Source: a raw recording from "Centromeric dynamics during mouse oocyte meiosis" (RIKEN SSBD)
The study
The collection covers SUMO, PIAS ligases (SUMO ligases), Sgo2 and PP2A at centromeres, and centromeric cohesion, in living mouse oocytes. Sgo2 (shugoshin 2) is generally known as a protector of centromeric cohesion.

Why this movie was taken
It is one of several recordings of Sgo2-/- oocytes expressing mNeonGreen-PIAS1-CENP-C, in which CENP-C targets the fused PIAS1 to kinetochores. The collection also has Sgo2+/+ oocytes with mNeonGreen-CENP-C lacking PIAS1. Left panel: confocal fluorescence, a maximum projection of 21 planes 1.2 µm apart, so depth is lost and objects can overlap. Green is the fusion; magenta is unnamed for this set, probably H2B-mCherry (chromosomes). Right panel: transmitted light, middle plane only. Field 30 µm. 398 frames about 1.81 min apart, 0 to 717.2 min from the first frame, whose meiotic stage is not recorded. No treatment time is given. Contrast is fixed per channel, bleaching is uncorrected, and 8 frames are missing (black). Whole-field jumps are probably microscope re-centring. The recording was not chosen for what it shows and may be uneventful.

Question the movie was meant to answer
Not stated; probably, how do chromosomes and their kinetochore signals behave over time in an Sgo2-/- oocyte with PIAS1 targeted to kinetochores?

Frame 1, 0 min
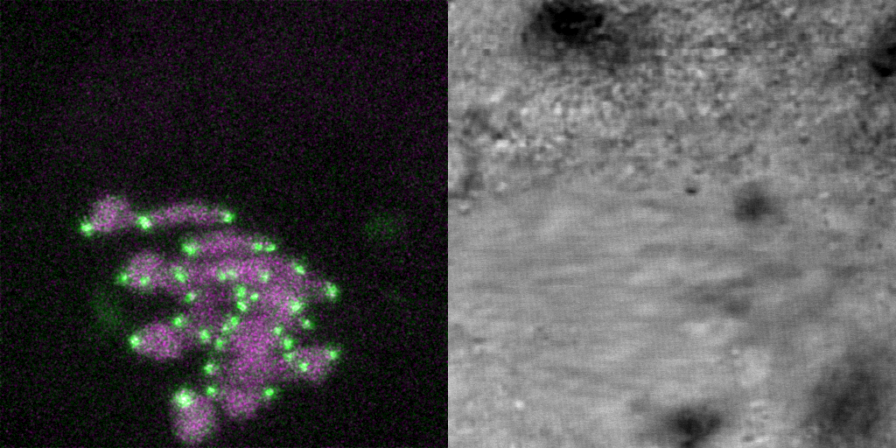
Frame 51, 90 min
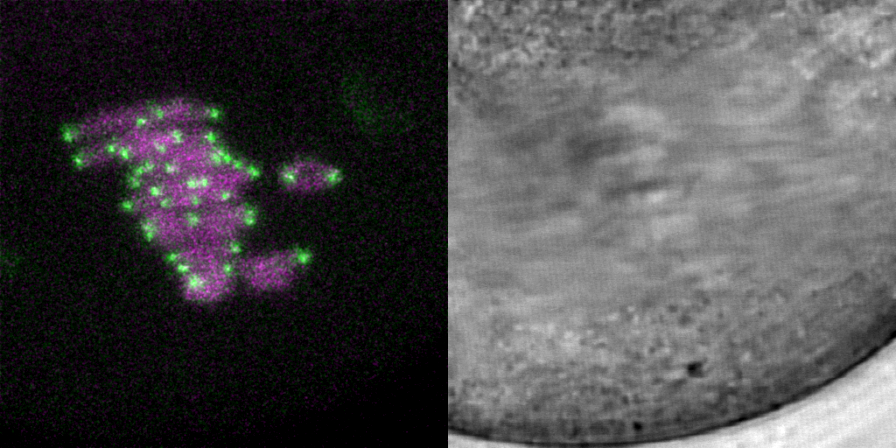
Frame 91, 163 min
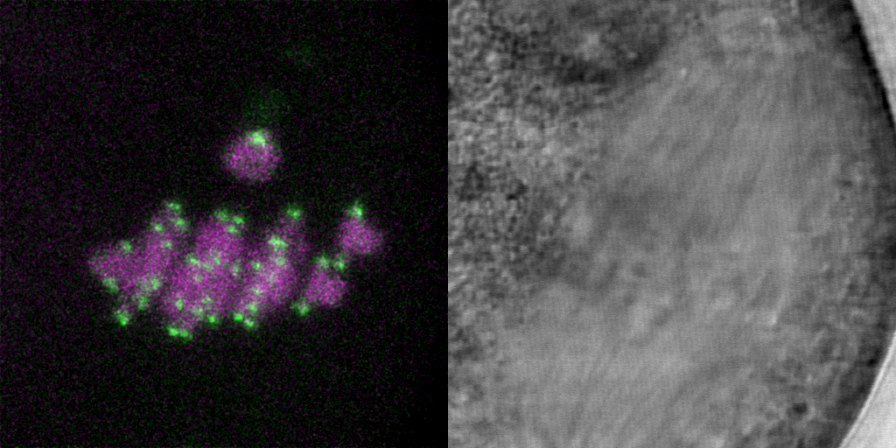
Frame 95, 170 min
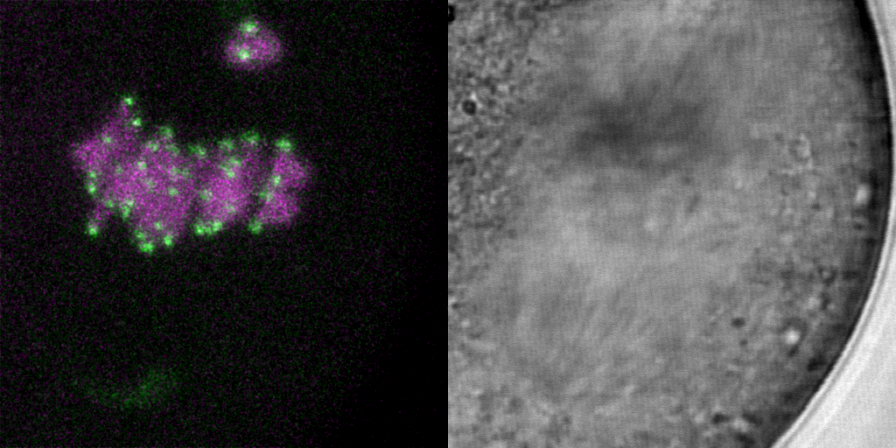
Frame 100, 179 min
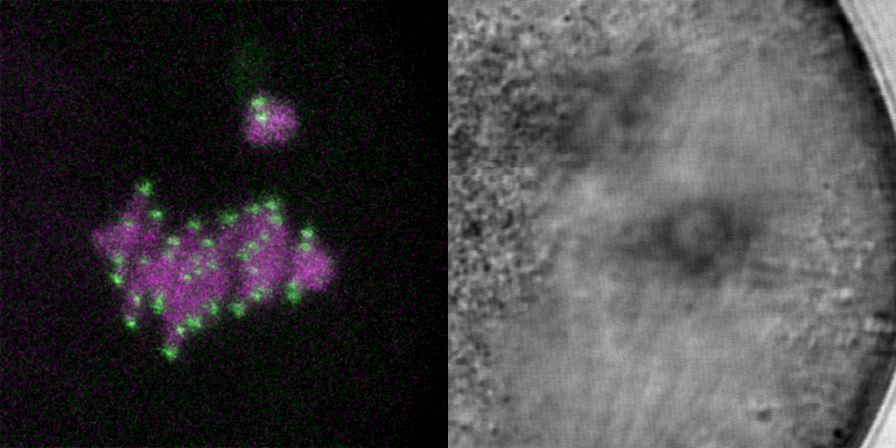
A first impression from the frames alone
The unaligned chromosome changes poles at fairly even intervals, then stops changing for about 100 min before anaphase. From the tracked positions, the chromosome crosses at about 13, 41, 73, 91 and 120 min, so the intervals are roughly 18-32 min. It then stays at one pole from about 126 min to anaphase at 224 min. Known biology: misattached kinetochores are released by error correction, and kinetochore microtubules become more stable late in meiosis I. Inference: each crossing is a full release and recapture, and correction weakened after about 2 h, locking in a one-sided attachment while the checkpoint went on to be satisfied. It passes round the plate edge, which suggests travel along the outside of the spindle. PIAS1 at kinetochores could affect the release rate, but this is one chromosome with only four intervals.

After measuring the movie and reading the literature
Stray chromosome switches spindle sides, then stays put
In one mouse egg cell lacking Sgo2, out of four such cells looked at, a single stray chromosome pair appears to change spindle ends five times in about two hours, mostly round the edge of the other chromosomes, then stays on one side for about 100 minutes until the chromosomes separate.

First, what is missing. The decisive tests (3D tracks, microtubule, Aurora and checkpoint markers, and an Sgo2-/- oocyte without tethered PIAS1) cannot be run here. The one fair repeat, L8, does not show shuttling. What follows is one chromosome in 1 of 4 Sgo2-/- movies.

In meiosis I the two kinetochore groups of each chromosome pair (bivalent) must attach to opposite spindle poles. In this oocyte one bivalent fails to. I measured its position along the axis between two green patches at the spindle ends, found on both sides in 116 of 122 frames, so camera jumps and in-plane rotation do not explain its movement.

The observation holds. It crosses the plate at 13.6, 40.5, 72.8, 89.8 and 123.1 min, then stays on one side for about 101 min to anaphase. Four of five crossings pass the plate edge, 6-9 µm off axis; at 40.5 min it is hidden for two frames, so identity there is inferred. The long silence has P about 0.03-0.07, chosen after the fact.

Mean kinetochore position leads at 5 of 5 crossings, but several frames before the 89.8 min crossing point backwards, and plate neighbours may contribute. From about 157 min both kinetochore groups face one pole (about 24° off axis, against 75° at 124-155 min). This orientation lasts to anaphase, although the chromosome moves off axis again in the last four frames, and brief pole-directed episodes also occur earlier. A sharp two-state switch is therefore not established.

The interpretation is partly supported. One-pole orientation late is consistent with the kinetochore geometry. Full release and recapture, weakened correction and a satisfied checkpoint are untested. Sliding on lateral contacts fits about as well, and agrees with sgol2-null oocytes, which have delayed bi-orientation, more lateral attachments and raised Aurora B/C activity (PMC3816256). The spindle turns about 83° during the final dwell and lies near the cortex, which may contribute.

In L8 at least three chromosomes are unaligned; one stays on one side for about 70 min, nearly to anaphase, without a shuttling phase. L6's stray bivalents align. L1 and the two Sgo2+/+ movies offer no comparable stray chromosome in sampled frames. 

Projection hides depth, so the outer path is apparent only, but it cannot produce the repeated side changes if identity holds.

The source paper could not be read. Movement of centromeres between poles during attachment is known in fission yeast (PMC8061696), and similar speeds in mouse meiosis II (PMC6680117). What remains is a timed single example of a known kind.

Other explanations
The probabilities overlap; several may act together.
1. Full mono-polar attachment with Aurora-driven release and recapture at each crossing, correction weakening late (first reader). For: brief pole-directed kinetochores after crossings (frames 42-44, 52-53); long final dwell. Against: kinetochores mostly face the spindle interior in early dwells; L8 chromosomes stay one-sided for about 70 min without a shuttling phase. No Aurora or microtubule readout. About 25%.
2. Geometry: the axis turns about 83° between 124 and 224 min and the spindle lies near the cortex, which could close the outer route. Against: does not by itself turn the kinetochores to pole B. Contributor, about 25%.
3. Chance at a constant rate: P 0.03-0.07, post hoc. About 20% as a full account of the long silence.
4. Identity swap at 40.5 min (two hidden frames), about 10%; would split the track. Axis artefact is made unlikely by the pole tracking, if the patches are poles.
5. PIAS1 tethering or overexpression: no control in the set; cannot tell.

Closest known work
Nearest opened: PMC3816256 (Rattani 2013, eLife; passages). Same: sgol2-null mouse oocytes, meiosis I, live H2B-mCherry, delayed bi-orientation, loose contact with the spindle surface, more lateral attachments, raised Aurora B/C activity. Differs: the passages read do not describe repeated side switching or a late one-sided dwell; its videos, themselves z-projections, were not seen and may contain it. What is left as new: a timed track of one such bivalent. 
PMC6680117 (opened, passages): mouse meiosis II, distant chromosomes up to 15 µm from the equator moving about 1 µm/min, syntelic ones near poles. Similar speed; other division. 
PMC8061696 (opened, passages): fission yeast centromeres move back and forth between poles during attachment. Same principle. 
Kitajima 2011 (Cell; not opened, cited in PMC3816256): error-prone bi-orientation in mouse meiosis I by full kinetochore tracking; may already show side switching. 
PMC5957430 (abstract) and PMC3220673 (abstract): kinetochore tracking in fly spermatocytes; one bivalent and the checkpoint in mouse oocytes.

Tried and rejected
Stage jumps or in-plane rotation as the cause: rejected by the per-frame pole axis. A period: not testable with four intervals. Automatic segmentation alone: fails at the plate and picks a second bivalent at frames 50-51; 14 frames placed by hand, frames 8, 20, 23, 24 left unmeasured. The speed fit at 11-16 min (0.08 µm/min) is meaningless (too few points, fit warning). The pooled early kinetochore angle (79°, 0-122 min) averages both sides and is not used. Repetition: sought in five movies, not found. Kinetochore lead was not re-measured with a smaller circle, so neighbours may contribute. Which set the homologues join was not resolved, because the upper set leaves the field from frame 127.
PROJECTION: depth is lost, so "round the edge" could be over or under the plate, lateral distances are minima, and the return to 2 µm lateral could be partly turning in depth. Projection could not create the repeated changes of axial sign if identity holds. The axial kinetochore offset in the late dwell is also not expected from turning about the axis alone. No averaging or excerpting was used in the track.

